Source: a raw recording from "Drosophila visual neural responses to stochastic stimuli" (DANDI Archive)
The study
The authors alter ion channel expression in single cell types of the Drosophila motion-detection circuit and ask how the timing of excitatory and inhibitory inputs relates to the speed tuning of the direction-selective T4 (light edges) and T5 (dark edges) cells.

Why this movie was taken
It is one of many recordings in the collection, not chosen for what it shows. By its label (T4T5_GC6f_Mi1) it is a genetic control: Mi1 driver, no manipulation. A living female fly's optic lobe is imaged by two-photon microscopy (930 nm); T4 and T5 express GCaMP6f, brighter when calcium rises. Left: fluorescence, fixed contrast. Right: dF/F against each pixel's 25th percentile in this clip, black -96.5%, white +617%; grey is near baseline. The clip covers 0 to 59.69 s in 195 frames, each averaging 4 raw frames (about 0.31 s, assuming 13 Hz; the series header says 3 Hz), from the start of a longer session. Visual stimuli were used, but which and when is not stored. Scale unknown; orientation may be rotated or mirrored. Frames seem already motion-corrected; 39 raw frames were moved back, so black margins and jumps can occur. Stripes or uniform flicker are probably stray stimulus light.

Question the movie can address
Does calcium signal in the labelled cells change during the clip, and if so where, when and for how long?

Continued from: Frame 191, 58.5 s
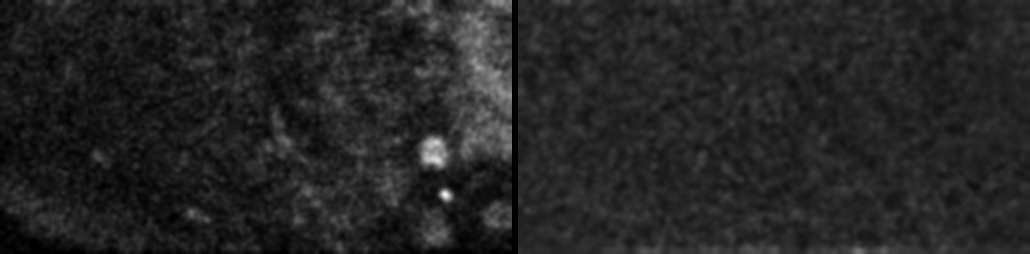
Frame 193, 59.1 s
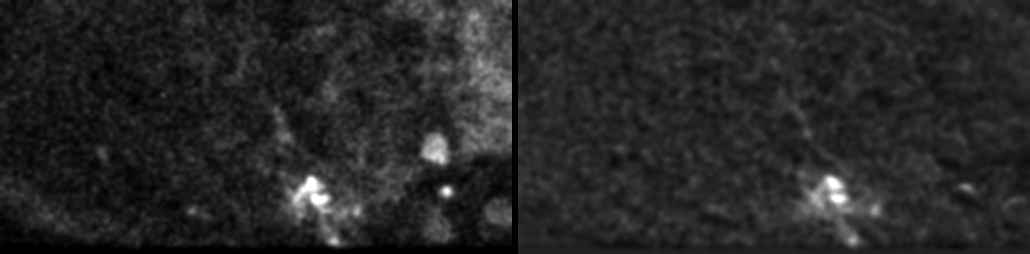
A fifth bout of calcium activity begins in T4 and T5. The cells are at rest at 58.5 s. By 58.8 s two adjoining compartments and a branch running toward the tissue margin have risen weakly, and by 59.1 s the same compartments are saturated, with processes and a small spot beside them also active. They brighten in place, probably as boutons or neurite segments of one or a few cells whose voltage-gated calcium channels have opened, while GCaMP6f accumulates signal. The compact bodies barely move at 58.8 s, so the onset is calcium.

A thin strand now links this group to the short process farther inward. It is probably a neurite of an active cell, although slight tissue displacement at 59.1 s could contribute.

These are the compartments that opened the first bout, with the same branch toward the margin, so the same cells have probably been driven again by the same kind of motion. Onset comes about 13 s after the fourth, and four of five other control flies also become active between 58.8 and 59.7 s, which again points to a shared stimulus.

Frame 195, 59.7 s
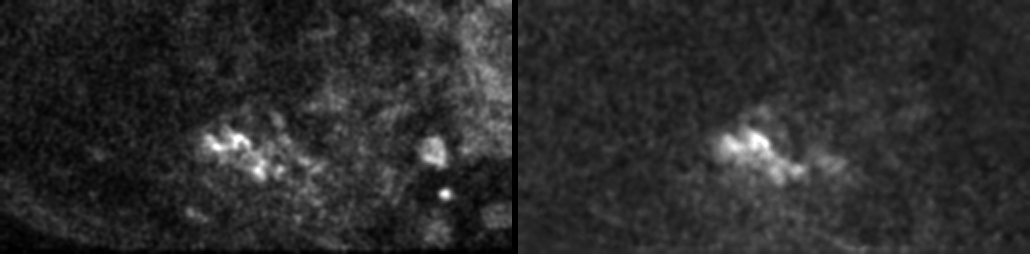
The fifth bout of T4/T5 calcium activity now travels inward, away from the tissue margin, supplying the direction that was missing at 59.1 s. By 59.4 s the first compartments have dimmed in place while a chain of bead-like compartments beside them, probably boutons, lights up. By 59.7 s the first group and its branch toward the margin are nearly silent, the chain's inner end is strongest, and weaker activity trails behind it. This handover again fits an edge exciting successive retinotopic columns.

Displacement edges around the compact bodies at 59.4 s show slight movement, but they vanish by 59.7 s while the front keeps advancing, so movement cannot explain the sequence. The thin strand breaks up and fades, leaving its link to the active group uncertain.

The sequence repeats the opening of the first bout: the same processes light up in the same order, as expected if the same columns see the same motion twice. The direction matches the first two bouts and opposes the third and fourth, as expected if cells preferring opposite directions share this plane. The clip ends mid-bout, so its duration is unknown. Without a stimulus record the exact motion remains inferred.

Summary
T4 and T5 turn sequential ON (T4) or OFF (T5) inputs into direction-selective depolarisation. Calcium then enters and brightens GCaMP6f. In this control fly the cells were mostly at rest, broken by five local bouts. The first (10.8 to about 13.8 s) travelled inward from near the tissue margin and ran off the field. A weaker second (23.1 to 25.5 s) followed the same direction nearly to the field edge. The third (33.2 to about 36.0 s) and the weak fourth (45.2 to about 48.3 s) travelled the opposite way, to the margin. The fifth (from 58.8 s) repeated the first bout's opening, the same processes in the same order, until the clip ended.

Within bouts, processes brightened and faded in turn while the front advanced steadily, at roughly 0.3 field heights per second in either direction, as expected if an edge at constant speed excites successive retinotopic columns. Groups faded with a half-time near 0.2 s, which GCaMP6f kinetics can account for, and no lingering calcium was visible between bouts. Four of five other control flies responded at nearly the same clip times, so a stimulus timed from the start of recording is the probable cause.

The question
Yes: calcium changes, in small groups of processes between the tissue margin and the opposite field edge, while the broad neuropil stays near baseline. Onsets fall at 10.8, 23.1, 33.2, 45.2 and 58.8 s. Complete bouts last about 2.5 to 3 s, with single groups often bright for under 1 s. The first bout leaves the field and the fifth is cut off, and all times depend on the assumed frame rate. The brain jumps at 12.0 s and shifts slightly at 33.5, 35.4 and 59.4 s, but tissue texture is kept and the shifts are far too small, or too well corrected, to explain the sequences. The strip lost from 12.0 to 13.8 s hides the first bout's starting site. The exact stimulus, and whether T4 or T5 gives each response, are not answered.

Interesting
1. Activity travels in opposite directions in different bouts, over overlapping ground and at similar speed. Cells preferring opposite directions may share this plane, perhaps in different lobula plate layers, as layers 1 and 2, and 3 and 4, hold opposite preferences (PMC5582866). I am confident of the reversal, less so of this cause. Test by presenting edges in known directions and mapping each process's tuning alongside a layer marker.

2. Strong and weak bouts alternate: the first, third and fifth are compact and bright, the second and fourth dim, with a long band along the margin. Some laboratories open T4/T5 recordings with light and dark edges in four directions (PMC13211874), so the alternation could reflect edge polarity, with T4 and T5 unequally represented here. This is a guess. Test with logged light and dark edges.

3. The brain jumped at 12.0 s, about 1.2 s after the first bout began. Two of the four other flies that respond in step also shifted during their first bout, and again during their third. The fly may be reacting to the stimulus, or movement may strengthen the response. The other two hardly moved and still responded, so movement is not required. Test by filming behaviour with logged stimuli.

